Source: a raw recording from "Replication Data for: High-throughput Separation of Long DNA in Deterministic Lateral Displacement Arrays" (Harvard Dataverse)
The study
The authors pump purified, dye-stained DNA through PDMS micropillar arrays (deterministic lateral displacement), in which large objects can be pushed sideways while small ones follow the flow. They vary DNA length, concentration, pressure and array design. There are no cells or enzymes.

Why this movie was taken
It belongs to a re-run test of whether fast flow through the gaps breaks long DNA: sample is run, fractions are collected and run again. This is the first pass (inferred from file order): phage T4 DNA, 166 kbp, 12 µg/mL, in 1x TE with Pluronic, at 3000 mbar, about 29 mm/s in the gaps. The view is the array outlet; flow runs bottom to top (inferred). Sample was fed in along one side beside DNA-free buffer. Grey is widefield YOYO fluorescence of DNA; pillars are unstained (pitch about 18 µm, gaps 2.8 µm, row shift 1/50). 10x, 1.6 µm/pixel; 220 consecutive frames 51.7 ms apart (exposure 50 ms), 24.27 to 35.60 s of a 60 s recording. Flow start is unknown. Moving DNA is motion-blurred, single molecules are not resolved, and apparent pattern motion may be aliased.

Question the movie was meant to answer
How is the DNA distributed across the array outlet on this pass at the highest pressure, for comparison with the re-runs?

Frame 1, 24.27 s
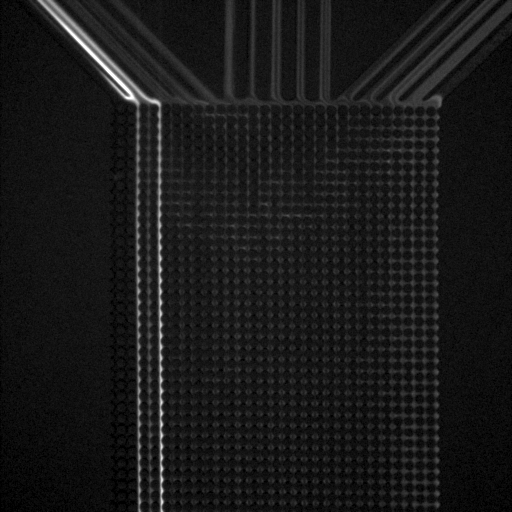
This is a cell-free system: stained phage T4 DNA is driven through a pillar array. At rest, a 166 kbp molecule is a loose coil a few micrometres across, large enough for the slightly tilted pillar rows to bump it sideways. Smaller objects zigzag around the pillars and, on average, follow the flow. At about 29 mm/s, shear and extension in the gaps should stretch each molecule far faster than it can recoil, probably into threads spanning several pillars. Crowding at 12 µg/mL is uncertain: for the shorter λ DNA, 400 µg/mL was calculated as about four times the overlap concentration (PMC10893274). T4 should overlap at lower concentrations, so neighbours may interact, but overlap is not established here. The test is whether DNA survives this pass intact: fragments should be displaced less, but one pass alone cannot establish breakage.

DNA is already flowing and sorted at the outlet. Most conspicuous YOYO signal lies in two narrow streams, separated by a weaker lane, near one side wall; they turn into the outlet channel on that side. This is probably the displaced fraction gathered near the collecting wall, though the feed side is not visible. The few lanes outside it are nearly DNA-free. Weaker DNA fills the rest of the array, rising toward the opposite wall and reaching the other outlets. It may be undisplaced T4, shorter fragments or DNA spread by mixing. The 50 ms exposure averages travel past tens of pillars, so the patchy cross-links between pillars cannot be read as single molecules.

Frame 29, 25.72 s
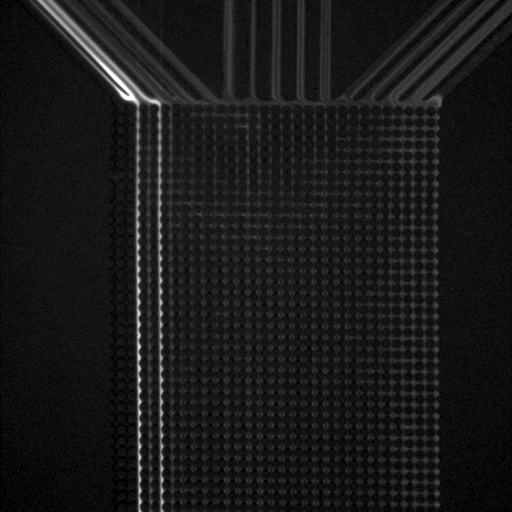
Sorting at the outlet holds steady while the supply to each lane fluctuates. The two DNA-rich streams keep their positions and the outer lanes stay nearly empty. Flow replaces the DNA in view within a frame or two, so newly arriving molecules must be taking the same paths.

The share between the streams is uneven: the inner one carried more signal at first, and by now the two are nearly matched. The balance shifted back and forth in between, so this is not a trend. The middle lane swings more strongly in proportion: it was richest near 24.58 s, nearly emptied along its visible length near 24.84 and 25.6 s, and refilled each time. DNA probably arrives unevenly, perhaps because stretched coils interact and disturb the flow upstream; pump fluctuations alone would not easily redistribute DNA among the lanes.

Where the outer stream leaves the last pillars, its DNA intermittently bulges toward the DNA-free side and trails a thin strand along the outlet, as it does now. The turning flow is therefore already unsteady.

Sideways links near the outlet also rearrange, without a resolvable direction. The weak DNA elsewhere shows no clear gain, so there is no sign of increasing fragmentation over this interval.

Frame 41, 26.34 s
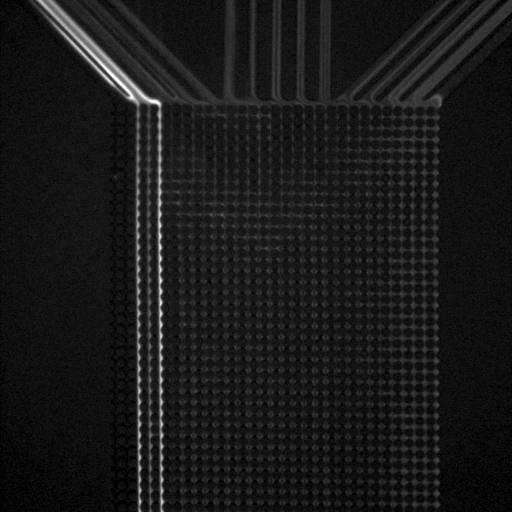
The displaced DNA is still confined to the same few lanes, but its division among them has shifted again. The inner stream now carries more YOYO signal than the outer one, and the weak lane between them is clearly stronger. That middle lane also rose and fell earlier in the interval, and the balance wavered, so this remains fluctuation rather than progressive loss of displacement.

The lanes change along most of their visible length. They run straight past about 37 pillar rows, and at a row shift of 1/50 a change of one lane takes some 50 rows, so most lane assignment was probably made upstream. Elastic stress in stretched coils could intermittently deflect neighbours there, although an uneven feed is also possible.

At the exit the outer stream is thrown sideways. Near 26.18 s its hook swells into a blunt loop on the DNA-free side; by 26.34 s that DNA has been drawn out into a strand running down the outlet, nearly as strong as the main stream beside it. The outer lane is not especially rich meanwhile, which points to a local disturbance of the turning flow.

In the dilute DNA, sideways links keep re-forming in a similar zone before the outlet, which suggests a locally disturbed flow. The background shows no sustained gain, and the outermost lanes stay nearly empty, so these frames add no evidence of breakage.

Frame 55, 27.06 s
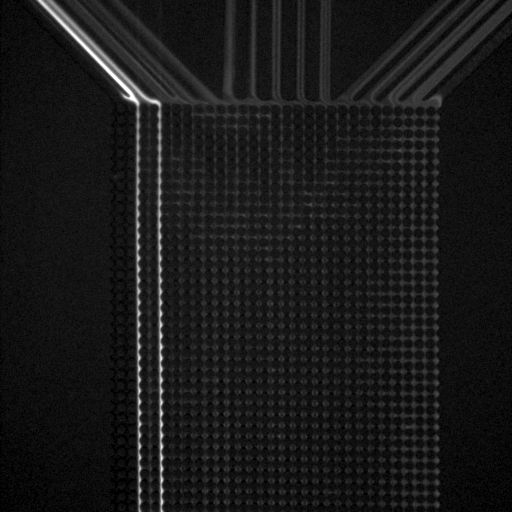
The array still delivers the displaced DNA to the same two streams, but little DNA now travels between them. The middle lane kept a clear YOYO signal through most of the interval, then nearly emptied along its visible length over about 0.2 s, mostly in the last 0.1 s. That is close to the time flow should take to cross the view, so the lane probably lost its supply upstream rather than leaking DNA here.

The streams also kept trading share: the inner one surged early, near 26.6 s, while the outer one was weak, and the outer one later recovered, though the inner still carries more inside the array. The middle lane does not simply follow either neighbour, which hints that DNA arrives in uneven portions. Intermittent interactions between stretched coils could cause this; so could an uneven feed.

The dilute DNA keeps rearranging its sideways links in the same zone before the outlet. Its signal is at most a few percent higher than before, so nothing here points clearly to fragments accumulating, although breakage upstream cannot be excluded.

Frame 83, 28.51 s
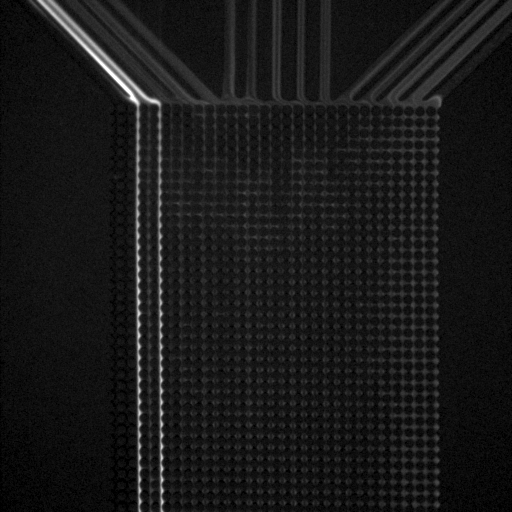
The array keeps the displaced DNA in the same two streams, and the middle lane refills and empties more than once. YOYO signal returns along its visible length, nearly disappears again near 27.48 and 28.15 s, and recovers each time, ending weak. Its earlier emptying was therefore one of a series of supply fluctuations, not a lasting change in sorting. The two streams still share the load unevenly, with the outer one now slightly stronger toward the exit.

The dilute DNA steps down by a few percent within about 0.2 s near 27.2 s, in the array upstream and in the zone of sideways links alike, which suggests a change in supply or flow division upstream. A DNA-rich patch also lies briefly beside the divider to the central outlet at 27.37 s, probably DNA held for a moment in slow fluid.

At the exit, the outer stream's DNA repeatedly swings into a hook toward the DNA-free side, then straightens, while its lane inside the array stays fixed. This points to a local disturbance in the turning flow. The shorter λ DNA, in a far more concentrated solution, relaxes over 1.43 s (PMC10893274), so DNA stretched in the gaps probably still carries elastic stress here; flow unsteadiness in the outlet channels could also contribute.

Dilute DNA shows no sustained gain and thus no new hint of breakage.

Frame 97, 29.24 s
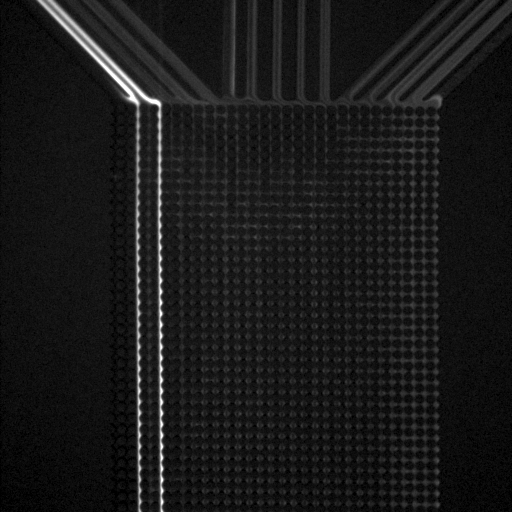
The array keeps the displaced DNA on the same two paths, but the inner stream gains share again. The two were similar for much of the interval. By the end the inner one carries clearly more YOYO signal along its whole visible length, and the paired bands in the outlet channel become more nearly equal. A gain seen along the whole lane again points to supply set upstream, not DNA crossing between lanes here. The middle lane meanwhile dwindles until it carries little more than the dilute lanes, nearly empty around 29.08 s and only slightly fuller now.

The outer stream's hook at the exit shrinks, then re-forms, including while the inner stream is gaining, so it does not require a surge of DNA in its own lane. This fits an unsteady turning flow, perhaps sustained by elastic stress in stretched DNA, though outlet-flow fluctuations would look similar.

Dilute DNA leaving by the central outlet switches paths at the start of the interval: within about 0.1 s of 28.51 s its edge strand moves inward, narrows and brightens, the next strand gains a faint companion, and both keep this form. Flow division between outlets has probably shifted to a new state. The dilute DNA shows no overall gain, so there is still no sign of accumulating fragments.

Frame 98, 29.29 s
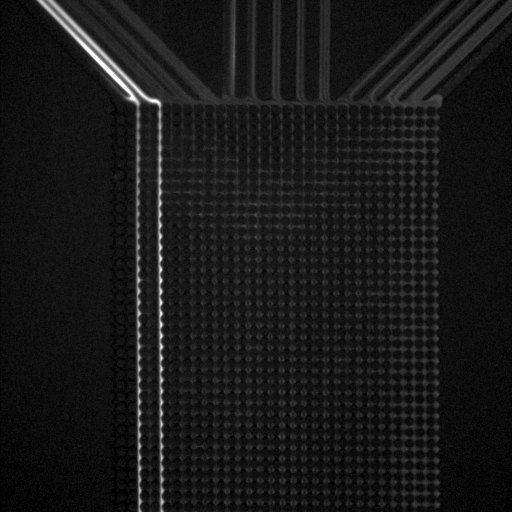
The array keeps its sorting over this single 52 ms step, but all three displaced lanes lose supply together. The outer and inner lanes carry less YOYO signal along their whole visible length than a moment ago, the inner one dropping most upstream, and the middle lane falls to its lowest level so far, about that of the dilute lanes. In the outlet channel, the outer stream's band strengthens and the inner one weakens. The likely reading is that a leaner portion has arrived from upstream while richer DNA is still leaving, so outlet bands and lanes need not match at any instant. With one frame pair, this may be no more than the usual fluctuation.

The outer stream's hook now trails a faint strand along its DNA-free side, so some DNA is probably being drawn into the outlet by the unsteady turning flow. Sideways links rearrange again. The dilute DNA shows no overall gain, adding no evidence of fragmentation.

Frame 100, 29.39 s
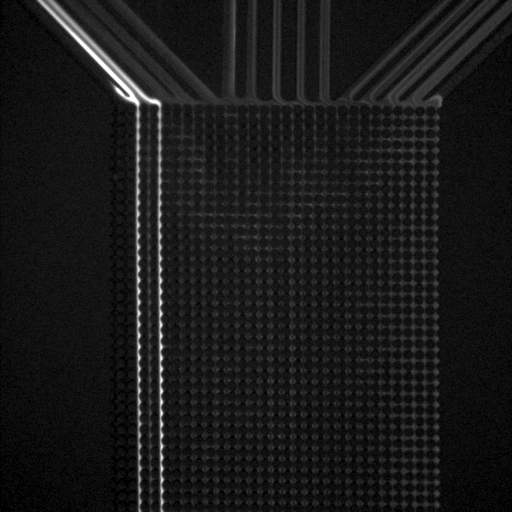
The outer DNA stream's exit has become more strongly deflected. Its small hook grows, mostly in the last 50 ms, into a blunt loop reaching into the DNA-free side, with a dark gap between it and the main stream. The lane feeding it stays fixed, so the disturbance lies where flow leaves the pillars and turns. DNA may be circulating briefly in an eddy there, perhaps driven by elastic stress in stretched T4 coils, though a swing averaged over the exposure could look similar.

The outer lane regains YOYO signal toward the exit, supporting the earlier idea of a lean stretch passing through. Richer DNA arrives as the loop enlarges, but earlier hooks formed without such a surge, so this may be coincidence. The middle lane also strengthens along its visible length, again suggesting uneven supply.

In the dilute DNA, sideways links shift slightly upstream, and a central-outlet strand broadens. With no overall gain, there is no new sign of breakage.

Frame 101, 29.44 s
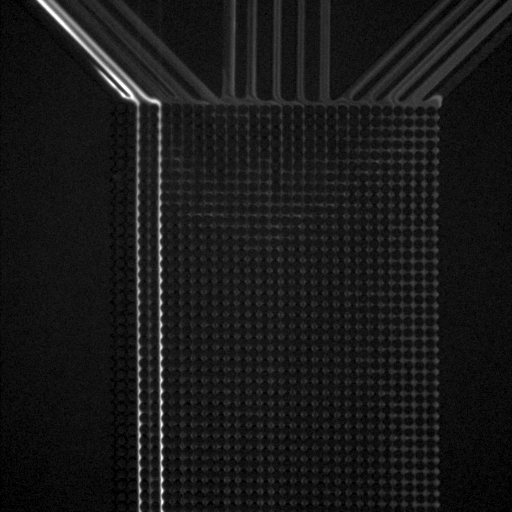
The DNA deflected at the outer stream's exit is being drawn out down the outlet channel. In one frame step, the blunt loop becomes a narrow hairpin whose outer strand reaches farther downstream, still separated from the main stream by a dark gap. This weakens my suggestion of a closed eddy. More probably, the turning flow threw DNA sideways into slower fluid near the wall, and that fluid is now carrying it away. The strand's end advances only some 40 µm in 52 ms, slow for this flow, although exposure averaging makes that a rough figure. Elastic stress in stretched T4 remains a plausible, untested trigger for the sideways swing.

The loop lengthens while both main lanes lose YOYO signal over their last dozen or so pillar rows, so a concurrent DNA surge is not needed to extend it. The middle lane also fades near the exit. Farther upstream the inner lane stays strong, consistent with another lean portion passing through.

Among the dilute DNA, sideways links rearrange without overall gain, giving no new sign of breakage.

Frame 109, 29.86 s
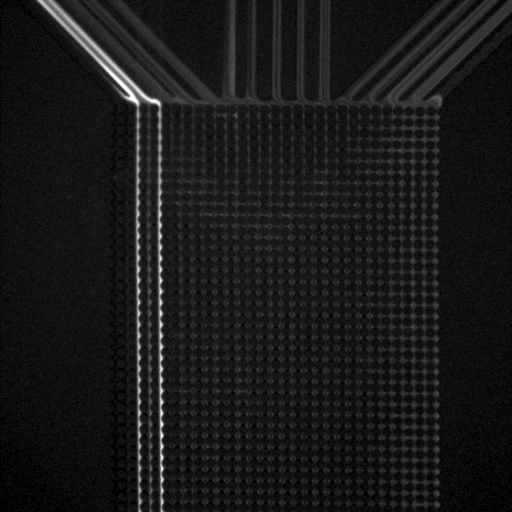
The outer stream's exit recovers from its large deflection within about 0.15 s. The hairpin's outer strand is first drawn out along the outlet channel beside the main stream. It then disappears as a separate strand, leaving a compact hook that wavers but does not grow into a loop again. This supports displaced DNA being stretched out and carried away rather than held in a lasting eddy. The quick return to a small hook suggests a pulse superimposed on a persistently disturbed turn. Elastic stress in stretched T4 could supply such pulses, but so could outlet-flow fluctuations.

Inside the array, the two main lanes stay fixed and the middle lane refills unsteadily along its visible length, dipping near 29.55 s and ending fuller than it began. The main lanes also regain YOYO signal toward the exit, so the lean portion has passed. The lane and hook changes do not track each other closely, so they probably have separate causes: uneven supply upstream and local flow at the exit.

Dilute DNA keeps rearranging its sideways links without overall gain, giving no new sign of breakage.

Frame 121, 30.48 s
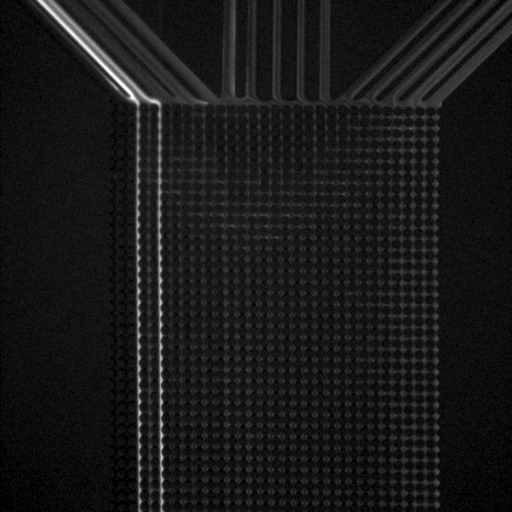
The flow at the exit switches state. Since the first frame, a DNA-rich patch had sat in the corner beside the wall opposite the displaced streams, with only a dim, speckled strand leaving past it. Between 30.37 and 30.43 s, within one frame step, the patch vanishes and that outermost strand fills with DNA. Trapped DNA probably washed out of a stagnant corner, or an obstruction cleared, opening the path along that wall.

At 30.37 s a second DNA-rich patch appears, where dilute DNA leaves the last pillars beside the divider to the central outlet, and it fades over about 0.1 s. Lasting that long in such fast flow, it probably marks DNA briefly held in slow fluid, or perhaps a tangled clump; its link to the corner change is unproven.

The displaced DNA stays in the same lanes. The middle lane is well filled near 30 s; the inner lane peaks at 30.27 s, then weakens while the outer one strengthens until 30.43 s; by 30.48 s outer and middle have both thinned.

The outer stream's hook twice opens into a narrow hairpin and closes once in between, so the earlier return to a small hook was only a pause. The second opening ends as its own lane dims, again favouring a local disturbance over a DNA surge. Dilute DNA shows no general gain, hence no new sign of breakage.

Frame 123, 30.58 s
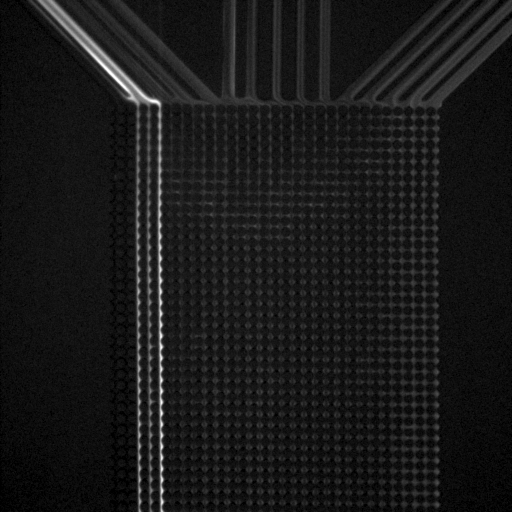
The array abruptly reassigns displaced DNA to the middle lane. YOYO signal there is faint at 30.48 s, begins to rise at 30.53 s, more upstream than near the exit, and by 30.58 s is strong along the whole visible length, while the outer lane dims and the inner lane stays strongest. Filling some 650 µm within about 0.1 s, upstream end first, means the DNA arrived with the flow rather than leaking across here. The opposite changes hint that some DNA bound for the outer lane was bumped one lane less, perhaps through interacting coils, though uneven supply remains possible.

A small DNA-rich crescent curves around one pillar in the nearly empty outer lanes, in one frame only. Moving DNA would streak, so a molecule or tangle probably caught there briefly; stained debris could look similar.

At the exit, the hairpin shortens to a compact hook, and the patch beside the divider is gone. Dilute DNA shows no general gain, so nothing new suggests breakage.

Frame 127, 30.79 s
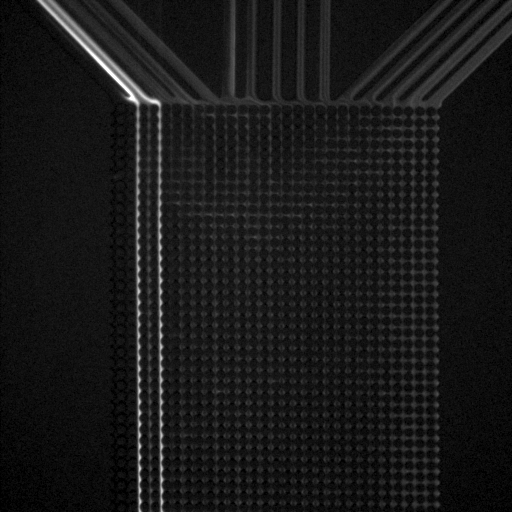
The array reverses its brief reassignment of DNA to the middle lane. That lane loses most of its YOYO signal along the whole visible length, largely within the first 0.1 s, and ends faint but not empty. The inner lane stays strong at first, then eases while the outer lane recovers, leaving the two nearly matched. The opposite changes in middle and outer lanes now run both ways, which fits DNA shifting by one lane upstream. The inner lane's decline means uneven supply could still explain part of it.

At the outer stream's exit, the hook is small through 30.69 s, then broadens toward the DNA-free side and brightens as its lane gains DNA. Earlier hooks grew while that lane dimmed, so a richer supply may make the hook easier to see without causing it.

Dilute DNA rearranges its sideways links, including some just before the central outlet, suggesting the unsteady flow reaches the last pillars. It shows no general gain, so there is no new sign of breakage.

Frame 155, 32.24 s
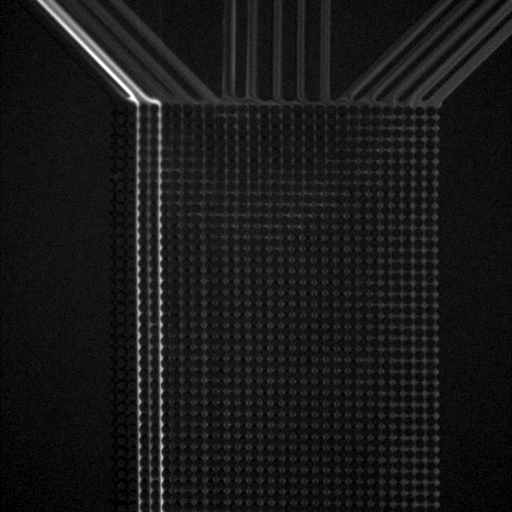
The array keeps delivering displaced T4 DNA to the same lanes, but the middle lane regains a share. Its YOYO signal returns unevenly, is strongest around 31.77 s, dips, and ends clearer than at the start. The outer lane is still well supplied at that peak. At 31.98 s both it and the middle lane are weaker while the inner stays strong, so a simple middle-outer swap, which I favoured earlier, cannot explain everything. Uneven supply probably contributes too.

Two short links now join the middle and inner lanes well upstream of the exit. Some DNA may bridge or cross between lanes here, though the exposure cannot show direction.

At the exit, the hook waxes and wanes, is weakest as the outer lane thins at 31.98 s, then returns. With less DNA to reveal it, the disturbed flow may have persisted unseen. Dilute DNA entering the central outlet again splits its edge strand in two, consistent with shifting flow division. Without general gain in the dilute DNA, nothing new suggests breakage.

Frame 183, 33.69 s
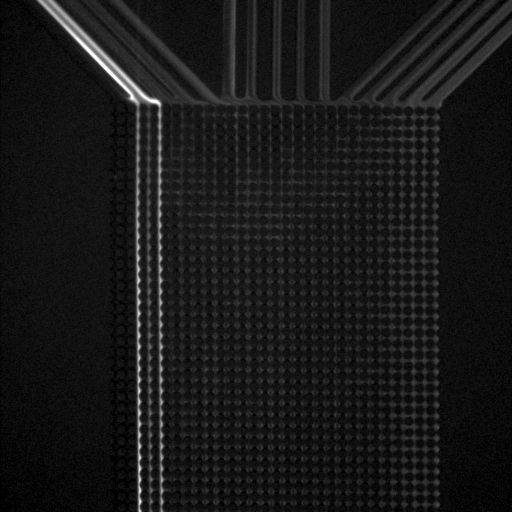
The array keeps displaced T4 DNA on the same two paths, but the load keeps moving between them. The inner stream dominates around 32.96 s; by the end the outer one matches or exceeds it upstream, while the inner remains stronger near the exit. This unevenness along the lanes again suggests DNA arriving in uneven portions. The middle lane stays supplied throughout without taking over.

The earlier links between middle and inner lanes do not persist, so they are weak evidence of steady leakage. A compact DNA spot appears between these lanes at 32.50 s, at a different pillar, and is gone one frame later. It is probably a briefly snagged molecule or tangle. In that next frame the first dilute lane beside the inner stream briefly carries extra DNA, so an occasional molecule may be displaced one lane less.

At the exit, the hook trails a faint strand, shrinks, widens around 33.2 to 33.3 s, shrinks, extends again into a long strand at 33.58 s and has retracted by 33.69 s, consistent with recurrent instability in the turning flow. Dilute strands on both sides of the central-outlet divider also regroup, the edge strand abruptly near 33.32 s, so flow division probably fluctuates there too. Dilute DNA shows no general gain, giving no new sign of breakage.

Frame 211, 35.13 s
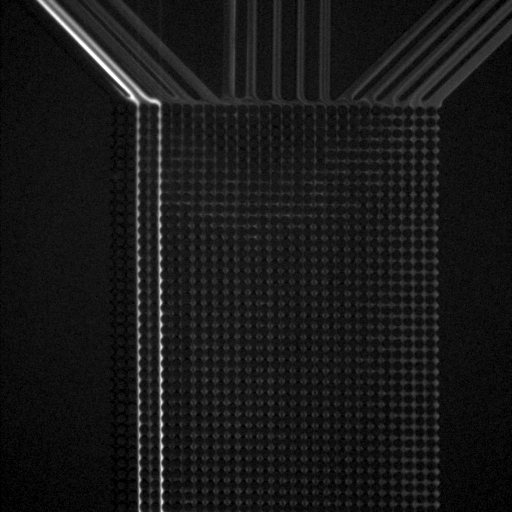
The array still sends displaced T4 DNA along the same paths, but briefly spreads it wider. From about 34.57 to 35.03 s the first dilute lane beside the inner stream carries extra DNA along its length. Near 34.7 s the inner stream is at its weakest while the middle lane is at its richest. DNA normally in the inner stream may then have been bumped one lane more or less upstream, though an uneven feed fits too.

The middle lane then loses nearly all its supply: YOYO signal drops sharply between 34.93 and 34.98 s and has almost gone by 35.08 s along the whole visible length. The outer lane surges during the drop, as if some DNA were bumped one lane farther, then dims by 35.13 s, when the inner one dominates.

The outlet responds: DNA fills the space between the paired bands when the middle lane is rich, and the bands separate again when it empties, as expected if the lanes keep their order through the turn.

The outer stream's hook swells into a large loop at 34.20 s, and its outer strand is drawn off down the outlet at 34.25 s, leaving a small hook; smaller extensions come near 34.0 and 34.67 s. The turning flow thus remains unsteady. Dilute DNA elsewhere rearranges its sideways links without overall gain, giving no new sign of breakage.

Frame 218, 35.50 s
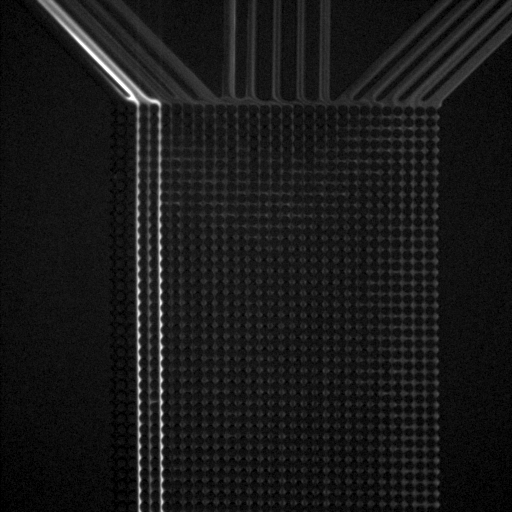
The array resupplies the middle lane almost as fast as it had lost it. YOYO signal returns within about 0.1 s, upstream slightly before the exit, dips near 35.39 s as the outer lane surges, then recovers. That dip fits displaced DNA being bumped one lane more or less upstream. Yet the middle lane refills without a lasting loss from its neighbours, and the inner lane stays stronger than the outer by the end, so uneven supply probably contributes too. In the outlet channel, DNA again fills the space between the paired bands, supporting preserved lane order through the turn.

A short link joins the middle and inner lanes far upstream in the last frame, perhaps a snagged molecule or brief crossing. At the exit, the hook opens into a hairpin around 35.34 to 35.39 s, closes within a frame, and reopens, so the turning flow stays unsteady.

Dilute DNA shows no general gain, so nothing here suggests progressive loss of displacement; whether T4 broke upstream needs the re-runs.

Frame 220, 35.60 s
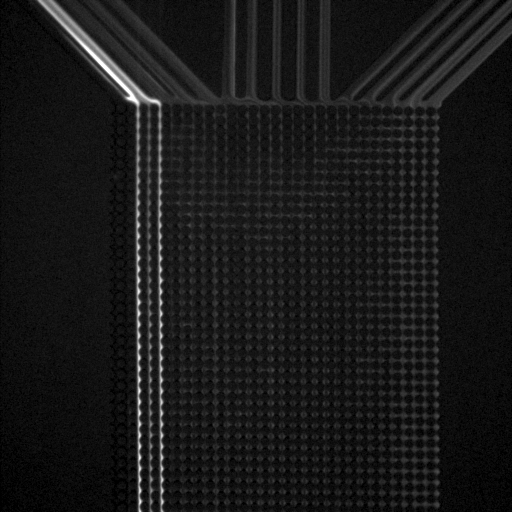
The array ends the recording with displaced T4 DNA still on the same two streams, now nearly matched as the outer gains and the inner eases, and with the middle lane clearly better supplied along its whole visible length. Over the last dozen or so pillar rows, both main lanes carry a few percent less YOYO signal at 35.60 s, which is within their usual fluctuation. The link between the middle and inner lanes is gone by 35.55 s, so it was brief and is not evidence of steady leakage.

At the exit, the turning flow draws the outer stream's hook into a narrow strand that by 35.60 s runs farther down the outlet beside the main stream. The feeding lane changes little meanwhile, so a local flow disturbance again seems more likely than a DNA surge; elastic stress remains an untested cause.

Dilute DNA rearranges its sideways links, some now nearer the exit beside the inner stream, without general gain. Nothing new suggests breakage.

